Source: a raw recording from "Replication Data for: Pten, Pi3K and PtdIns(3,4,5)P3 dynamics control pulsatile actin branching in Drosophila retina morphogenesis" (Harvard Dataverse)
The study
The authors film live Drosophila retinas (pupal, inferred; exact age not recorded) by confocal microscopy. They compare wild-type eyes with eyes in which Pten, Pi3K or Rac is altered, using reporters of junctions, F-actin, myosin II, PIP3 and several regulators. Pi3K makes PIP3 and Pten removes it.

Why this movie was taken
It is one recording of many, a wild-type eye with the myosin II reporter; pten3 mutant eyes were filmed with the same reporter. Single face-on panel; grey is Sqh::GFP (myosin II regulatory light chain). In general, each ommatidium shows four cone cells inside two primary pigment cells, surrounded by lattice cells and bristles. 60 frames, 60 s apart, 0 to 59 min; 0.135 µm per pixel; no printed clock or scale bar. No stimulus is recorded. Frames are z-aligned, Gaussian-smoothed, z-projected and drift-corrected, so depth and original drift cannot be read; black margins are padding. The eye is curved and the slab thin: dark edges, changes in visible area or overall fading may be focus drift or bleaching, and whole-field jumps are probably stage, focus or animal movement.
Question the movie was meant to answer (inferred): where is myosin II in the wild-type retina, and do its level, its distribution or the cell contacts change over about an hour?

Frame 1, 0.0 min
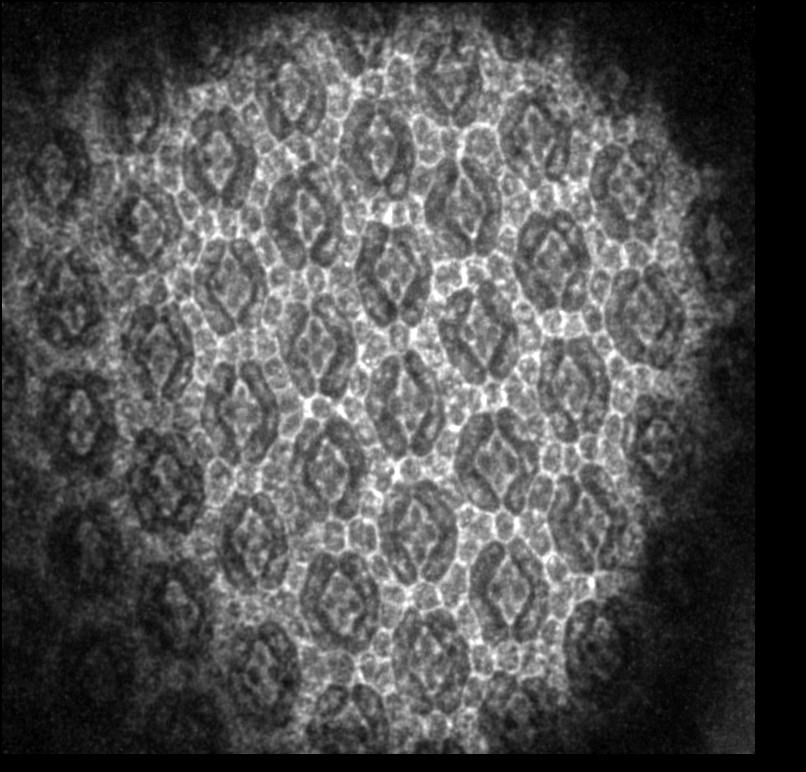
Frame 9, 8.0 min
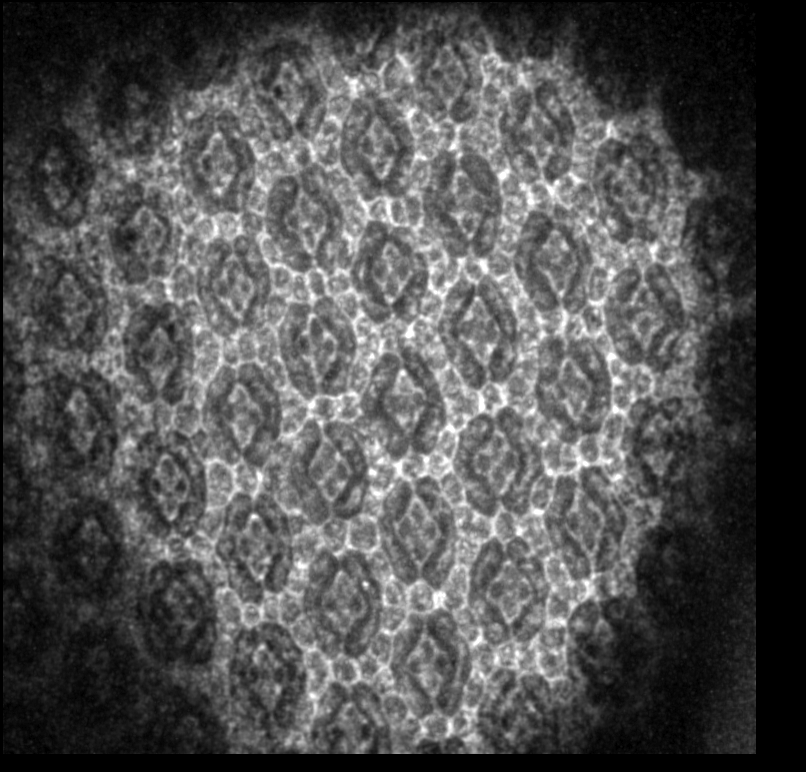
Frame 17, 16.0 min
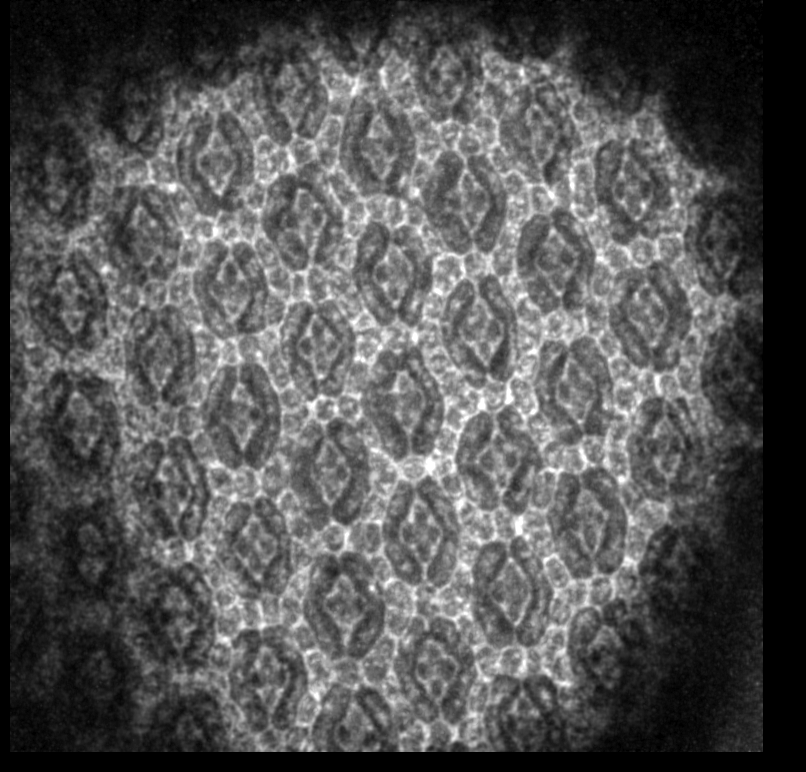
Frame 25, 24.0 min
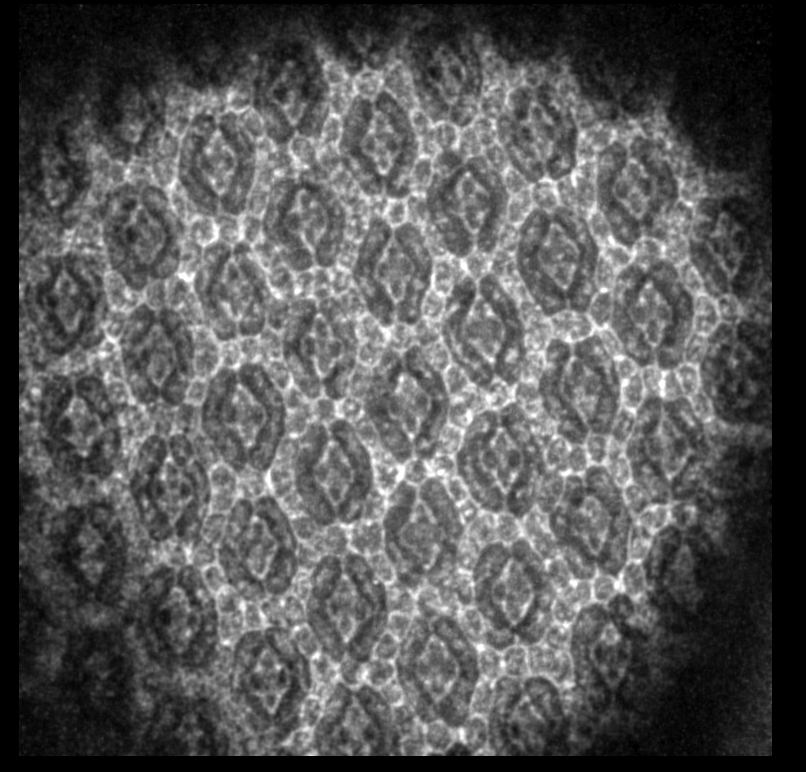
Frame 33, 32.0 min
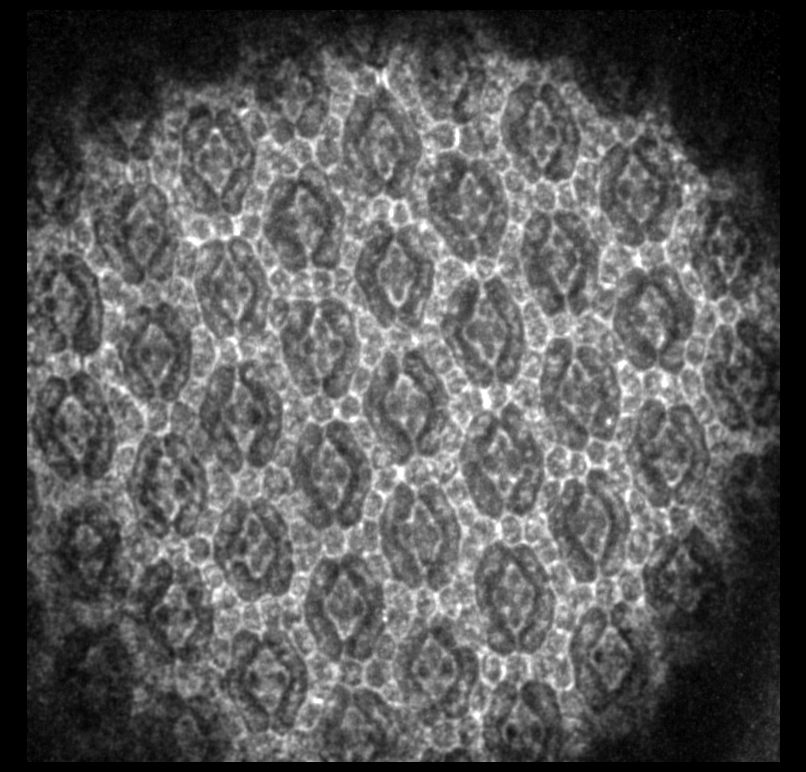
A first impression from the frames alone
Myosin load alternates between two contacts of the same lattice cell. Seen (notes and frames): one flanking contact leads at 0 and about 32-43 min, the opposite one at about 16-26 and 45-59 min, while the lattice pattern holds. Known: lattice contacts in this tissue pulse as contractile and protrusive networks alternate. Inference: the cell may have a limited myosin or Rho-activator pool that one contact takes at the other's expense, or tension on one side may recruit myosin on the other. Each contact holds its load for 10 min or more, much longer than the one- to two-minute flicker nearby, so there may be a second, slower time scale. This is one site, and chance alternation is not excluded.

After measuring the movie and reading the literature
Myosin swaps sides at one eye cell
In one filmed fly eye, myosin on two opposite short edges of one support cell swapped sides three times in an hour, probably because each edge brightens as it shortens; similar cells showed at most a weak, analysis-dependent tendency to do the same.

What decides the claim comes first. A myosin or Rho-activator pool shared within a cell predicts opposition between opposite contacts of lattice cells generally. It was not clearly seen: 187 opposite pairs in this movie average r 0.009 against 0.059 for contacts sharing no cell, and 281 pairs in a second wild-type eye show no clear difference either. No Rho sensor, inert membrane marker or perturbation was available, so mechanism is untested.

The swap itself is partly there, in one cell. Three leader changes occur, near 11, 25 and 44 min. The left contact leads in 11 of 12 frames at 32-43 min and the right in 15 of 15 at 45-59 min. Earlier it is untidy: left leads in 10 of 16 frames over 0-15 min, right in 7 of 11 over 16-26 min. Smoothed correlation is -0.66, but surrogate p is about 0.05-0.06 for a site chosen by eye.

The change looks like contact shape. The brighter contact is the shorter one (-0.85 and -0.91 here, -0.46 over all tip contacts measured), and here the lengths alternate (-0.87). Lengths come from the same myosin image, so this is suggestive. It fits published contraction and growth of lattice contacts.

Comparable tip cells give a weak tendency: 22 of 26 sites negative, pair mean -0.215 against -0.015; 16 of 22 sites and about -0.11 with another registration; 12 to 15 of 19 sites and -0.16 to -0.21 in a second wild-type eye. Against it, 11 of 37 pairs are positive, undetrended and fast signals show nothing clear, and lengths of paired contacts are not significantly opposed overall. The p values are uncorrected for the choices made.

Could processing produce it? Drift, bleaching and box size do not explain the named site, although its peaks lie near the display ceiling. The z-projection hides contacts that tilt in depth. Half-fields around tips do not rock in opposition, but contacts two apart, sharing no cell, were as negative as adjacent ones in one main-movie analysis, and not in the second eye. Local focus or projection effects remain possible, as does selection of a striking hour.

A second time scale is not resolved: contact memory falls smoothly to 0.10 at 8 min, and leaders change as often in true as in random pairs.

The nearest paper opened, PMC12848579, reports lattice-contact oscillations as established; only the weak tip-cell opposition could be new. The source paper and three related ones could not be read. I read this as a striking instance of known pulsing.

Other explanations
(1) Chance alternation of independent slow contacts, about 0.3. For: single-site p about 0.05-0.06 uncorrected; leader runs 5.9 per hour in true pairs and 6.0 in random ones. Against: negative bias at tips in two eyes, but it depends on detrending and smoothing.
(2) Limited myosin or Rho-activator pool per cell, about 0.05. For: the site still alternates in a 21x17 px box (-0.50). Against: all segmented lattice cells, 187 opposite pairs in the main movie, r 0.009 vs 0.059 for contacts sharing no cell (difference -0.05, 95% interval -0.12 to 0.015); 281 pairs in the second eye, difference -0.03 (-0.08 to 0.03). The match is imperfect: both 18-45 px, medians 25-27 and 35 px. After local mean removal the main-movie gap is -0.013 +/- 0.030 vs 0.053, so a slight effect is not excluded.
(3) Local tilt, focus rocking or projection, about 0.1. Against: half-fields around tips correlate at 0.01 and 0.17. For: contacts two apart, sharing no cell, also reach -0.13 and -0.12 (n 11) in the main movie, as large as the adjacent pairs in the same analysis; they are -0.04 in the other analysis and +0.09 and +0.07 (n 19) in the second eye.
(4) A separate slow clock: not resolved. Autocorrelation falls smoothly, 0.59 at 1, 0.23 at 5, 0.10 at 8 min; the named site's contacts are slower (0.47 and 0.33 at 5 min).

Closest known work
Nearest opened: PMC12848579 (passages) states that oscillations of contraction and growth of actomyosin at lattice-lattice contacts are established in the pupal eye, citing Del Signore 2018, Malin 2022 and 2024 and Rosa-Birriel 2024. Same tissue, contacts and pulsing. Left as possibly new: only the weak opposition of the two contacts flanking a tip cell.
PMC9209458 (opened, passages): cites the eye work as pulsed extension by branched actin counterbalanced by actomyosin shortening of each contact. Same mechanism, not paired contacts.
PMC5703647 (opened, passages): stochastic junction length fluctuations and myosin in fly notum; other tissue.
PMC5856465, PMC8908789, PMC10737437 (Del Signore 2018, Malin 2022, Rosa-Birriel 2024): tried, not in the open collection. The last, on pulses coordinated between cells, could already contain this.

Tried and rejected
Needed tests not run: Rho sensor, inert membrane marker, perturbation (not in the movies opened); hand-checked contact lengths; tip-cell test in pten3 eyes.
Came out against: undetrended and fast signals at tips; all-lattice comparison in two eyes; horizontal-axis cells in the general segmentation, main 0.01 vs 0.06, though second eye -0.08 vs 0.02; length-length over all tips; skip-one contacts as negative as adjacent ones in one main-movie analysis; runs per hour no different from random. The actin channel shows no excess opposition either (-0.018 vs -0.017; other movie 0.13 vs 0.16).
Multiple choices: five preprocessings and two measures were tried at tips, p values not corrected; pairs sharing a contact are not independent.
First segmentation included cone cells and missed many bars; its replacement still has false network lines, which may dilute an effect. A check failed on syntax; a check refused.

